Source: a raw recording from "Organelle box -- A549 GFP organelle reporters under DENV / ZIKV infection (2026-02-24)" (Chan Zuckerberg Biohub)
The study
Live A549 human lung adenocarcinoma cells, each well carrying one GFP-tagged organelle marker, were imaged in 3D every 6 hours on a spinning-disk confocal in two uninfected wells, a Dengue-virus well and a Zika-virus well. The collection allows organelles to be compared across these conditions.

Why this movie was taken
It is one uninfected control field, from well A1, among 18 uninfected fields (wells A1 and B1) with this marker. Nobody chose it for what it shows. Left panel: GFP-tagged MAP4, a marker for microtubules, as a maximum projection that may not span the cells' whole depth, shown with gamma 0.7; the brightest parts can saturate. Right panel: label-free phase of the same field, one plane. Scale 0.352 µm per pixel. Only 4 frames, at 0, 6, 12 and 18 h after the first; the infected wells had received virus a few hours before filming began. Cells can move, divide or detach unseen between frames. Contrast is fixed across the listed movies; bleaching, drift and focus are not corrected. Virtual-stain channels are not shown. Fields of one well may overlap and are not independent replicates.

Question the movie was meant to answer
How do the MAP4 signal, cell shape and cell number look over 18 h without virus, as a baseline for the infected wells?

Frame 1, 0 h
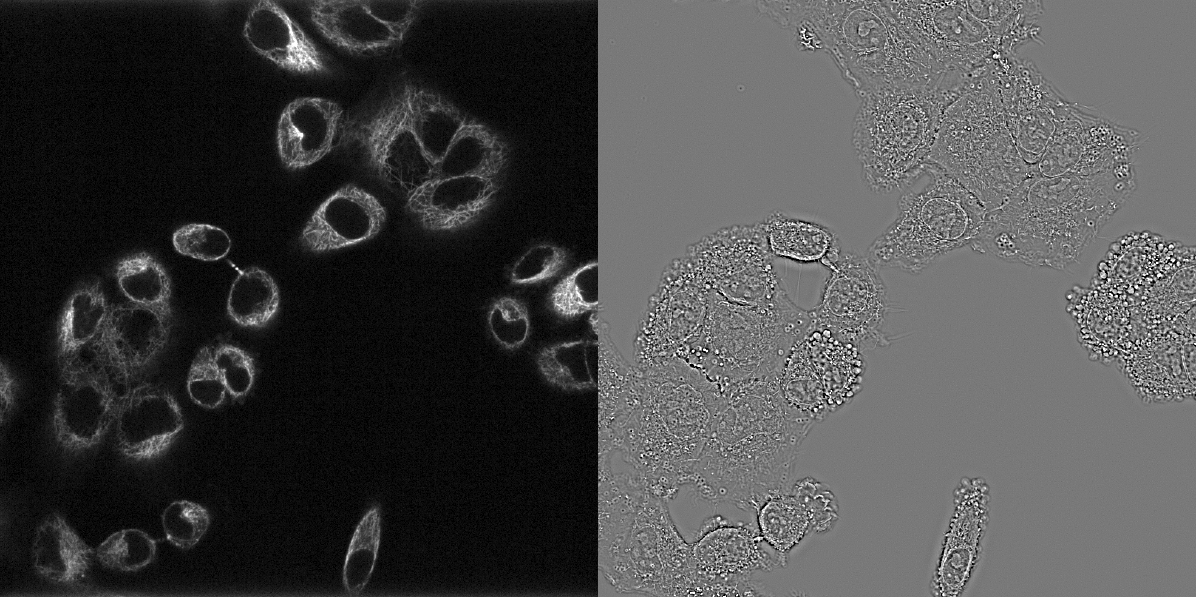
These A549 cells, an epithelial line from a lung adenocarcinoma, are growing in islands with open substrate between them, and they appear to be in a proliferating, mostly interphase state. MAP4 binds along the microtubule lattice and generally stabilises it, so its GFP tag reports the polymer tracks that position organelles, carry cargo and are rebuilt into a spindle at each division. Here MAP4 marks fine, curving filaments that wrap around dark nuclei, from which it is excluded. In one cell the filaments converge on a bright focus in a nuclear indentation, probably the centrosomal region. Phase shows thin cell margins extending well beyond the MAP4 signal; the projection may miss the lowest, flattest cytoplasm, so this need not mean microtubules are absent there.

Two cells remain joined by a thin, beaded MAP4-positive bridge roughly 8 µm long, most likely sisters in late cytokinesis, whose midbody microtubules have not yet been severed. They are respreading unequally: one is still compact and refractile, while the other already has a flat margin. A similar link near the lower edge suggests another recent division. No clear spindle is visible.

Several compact cells, most strikingly in the right-hand island, are packed with refractile spheres about 2 µm across. Many bulge past the cell outline, so they may be surface blebs as well as lipid droplets or other vesicles, and they are already present without virus.

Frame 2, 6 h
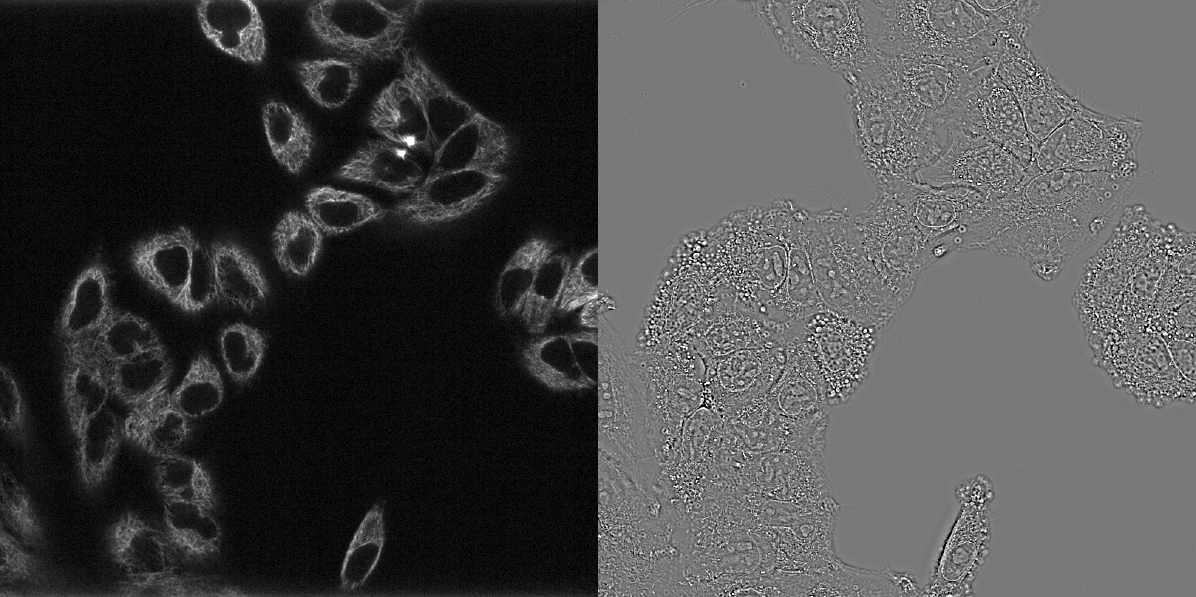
The uninfected cells are spreading, moving and dividing, so the separate islands are joining into a continuous sheet. MAP4-outlined nuclei rise from about 29 to 35 while cell cover grows only from about 43% to 49% of the field, so added cells matter more than flattening here. The bridged pair no longer shows its MAP4-positive link, and flattened cells now fill the gap beside it and reach the upper island. Abscission followed by respreading probably explains this, although six hours is too long to be sure which cells are the sisters. The lower link is also gone, replaced by packed interphase cells with MAP4 networks around their nuclei.

In the upper island, two intense MAP4 foci about 5 µm apart face each other across a narrow gap between two cells, where one large cell lay before. They probably mark microtubule bundles flanking a midbody, making this a newer division. Closely apposed centrosomal arrays are less likely, because one of these cells has a separate bright focus beside its nucleus with filaments radiating from it.

The elongated cell has barely moved, but a lamella of the lower sheet has almost reached its base. Granules persist at island margins, though they are sparser in the right-hand island, so motility and granularity vary between cells without virus.

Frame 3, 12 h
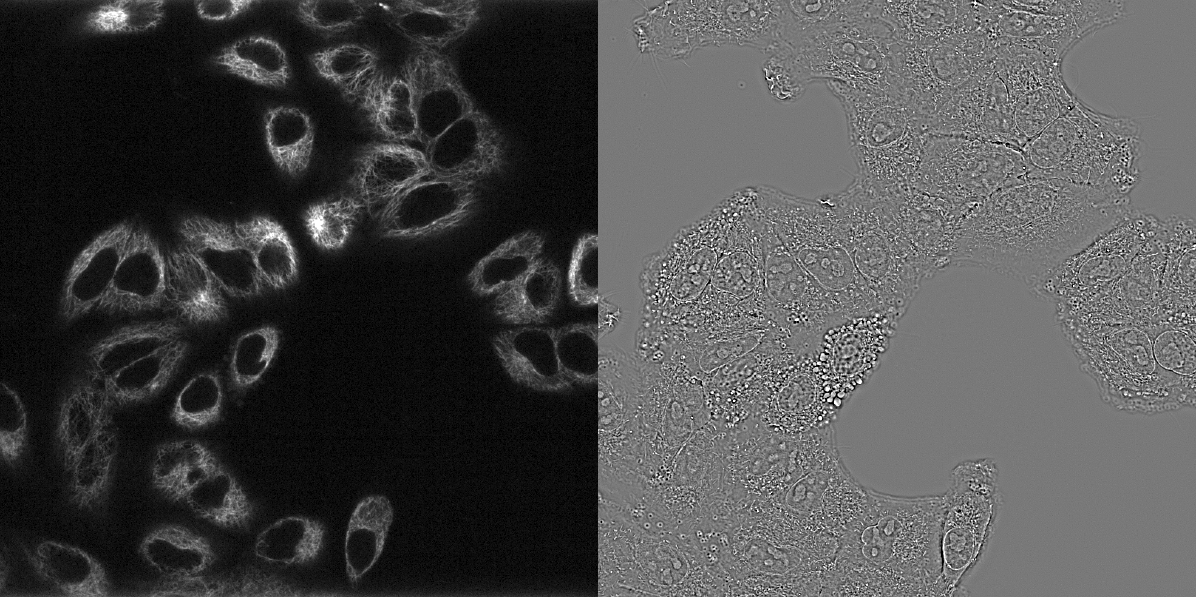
The uninfected sheet keeps closing its gaps, now mainly by spreading: cell cover rises from about 49% to 58% of the field while the nuclear count hardly changes. Thin lamellae now join the right-hand island to the upper one, and the lower sheet meets the elongated cell along its side. That cell's nucleus has scarcely moved, but its bubbly fringe has given way to a flat front. MAP4 remains concentrated around the nuclei, well behind these flat margins.

The two intense foci in the upper island are gone, and interphase networks surround the nuclei there, with filaments crossing over some of them. That favours a transient midbody over lasting centrosomal arrays, although abscission itself was not captured. A smaller pair of bright MAP4 beads now lies between two cells at the upper edge, possibly another midbody.

In the left island, cells have rearranged into close pairs, two nuclei separated by only a thin MAP4-lined strip. These may be recent sisters or simply crowded neighbours. Filaments radiate from bright foci in a cell there and in one beside the upper island, probably centrosomal arrays rather than spindles, since phase shows no rounding.

Granularity diverges between neighbours. The right-hand island has lost most of its granules as its cells flattened, whereas the most granule-laden cell keeps them, with a filamentous MAP4 network and an indented nucleus. Heavy granularity can therefore come and go, and can coexist with intact microtubules, without virus.

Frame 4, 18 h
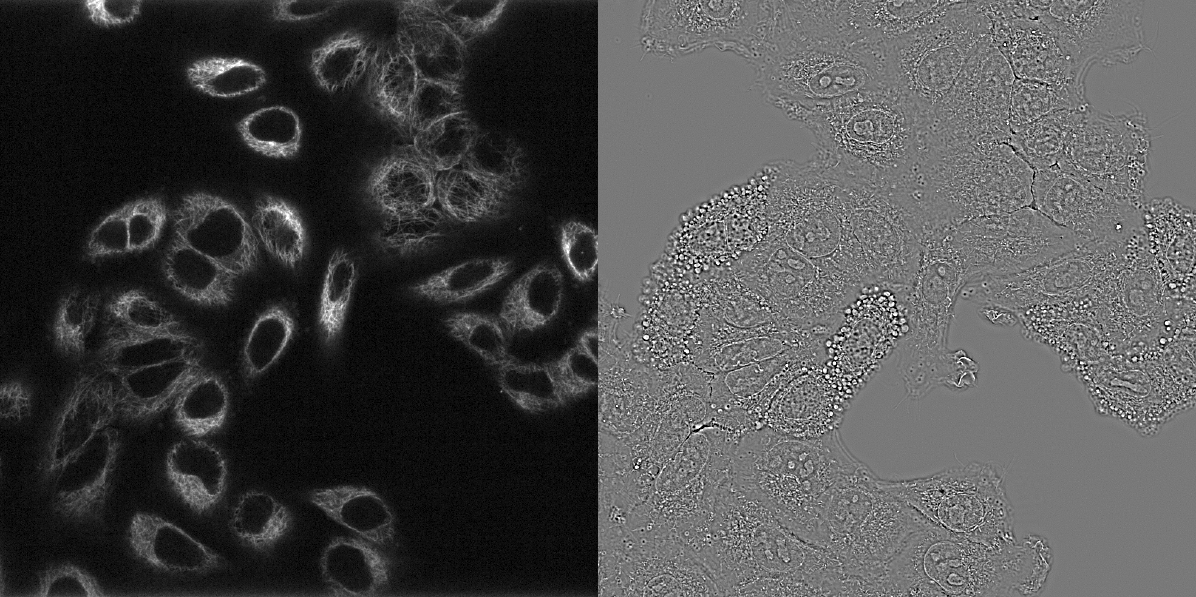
The uninfected sheet is now invading the remaining gap, with cell cover reaching about 68% of the field and about 41 MAP4-outlined nuclei, against 36 at 12 h. An elongated cell between the upper, left and right islands has pushed a flat protrusion with a ruffled tip into open substrate, reaching roughly 20 µm beyond its dense MAP4 array. Its MAP4 network is densest on the gap side of the nucleus, consistent with front-rear polarity; it may be the compact, bright cell seen nearby at 12 h. A right-island cell has also stretched toward the join.

The lower elongated cell is no longer recognisable: two broader cells occupy that margin, reflecting spreading, neighbour exchange or an unseen division.

In the upper island, MAP4 filaments now cross over most nuclei, more than at 12 h, while the dark clefts along cell borders persist from earlier. Crowding and cell-height changes may explain this. A focus shift across the whole field is less likely, because most nuclei in the other islands remain clear voids.

Granules have become heavier at the left margin and have partly returned in the right-hand island, where the cells had nearly cleared them by 12 h, yet MAP4 stays filamentous in both places. The most granular cell's nuclear indentation is no longer evident. Granularity can therefore fall and rise without virus and is not, alone, evidence of infection. No clear spindle appears.

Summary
MAP4 binds and generally stabilises microtubules, so its GFP tag follows the tracks that organise organelles, support cell polarity and are rebuilt for division. At 0 h, separate A549 islands contained interphase networks around MAP4-poor nuclei, and thin MAP4-positive bridges suggested late cytokinesis. By 6 h those bridges were gone, flattened cells joined the left and upper islands, and two intense facing foci, where one large cell had been, suggested another midbody. By 12 h those foci had gone too, a small bead pair at the upper edge hinted at a further one, and lamellae reached the right island. At 18 h an elongated cell, its MAP4 densest toward the gap, extended a ruffled protrusion into open substrate. The sheet expanded with more cells as well as spreading: cover rose about 1.6-fold and nuclei about 1.4-fold, so area per nucleus grew only about a tenth. Microtubules remained filamentous. No spindle was caught, although rounded cells with spindles appear in each of three other uninfected fields examined. The sampling interval alone does not explain this: with mitosis lasting about an hour of a roughly daily cycle, some 140 cell snapshots should include a few, so chance or a local lull is likely.

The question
The movie answers this largely for one field. MAP4 stays filamentous and mostly perinuclear in all four frames, with bright foci at 0, 6 and 12 h and filaments crossing more upper-island nuclei by 18 h. Total MAP4 signal over the cells rises about 40%, matching the rise in nuclei, so signal per cell changes little. MAP4-outlined nuclei number about 29, 35, 36 and 41, counted by eye; division and entry from outside the field cannot be separated, and unseen losses are possible. Cell cover rises from about 43% to 68% of the field, against 51% to 70% and 51% to 80% in two other uninfected fields. Cells become more connected, although elongated and granular cells persist. Bright foci, shape change and granules thus occur without added virus, but these fields cannot show what infection changes.

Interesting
1. The most granule-packed region at 0 h encloses two nuclear voids, but from 6 h on two separate neighbours lie there, so it was probably two adjoining cells rather than one binucleate cell. The paired voids at the left margin at 18 h remain open: a binucleate cell, unseparated sisters or close neighbours. Membrane and DNA labels with 10-minute imaging would decide.

2. Granules wax and wane: the right island loses most as it flattens by 12 h and partly regains them by 18 h. Many are spheres bulging past the cell outline, and in another uninfected field similar spheres hold faint, filament-free MAP4 signal. That favours cytosol-filled membrane blebs for some of them over lipid droplets or lamellar-body-like organelles, with moderate confidence. In freshly plated stem cells, blebbing stops as cells attach and spread (PMC6414319), which fits the loss on flattening. A membrane dye, a neutral-lipid dye and myosin II inhibition would test this.

3. MAP4 stays well behind the flat margins, including the advancing protrusion at 18 h, and signal is also weak near the margin in two other uninfected fields. Leading edges may contain few MAP4-coated microtubules, or the projection may miss their thin cytoplasm. I am fairly sure of the pattern and unsure of its cause. Tubulin and MAP4 imaged together through full-depth stacks would separate these, and MAP4 depletion would test whether it affects protrusion.

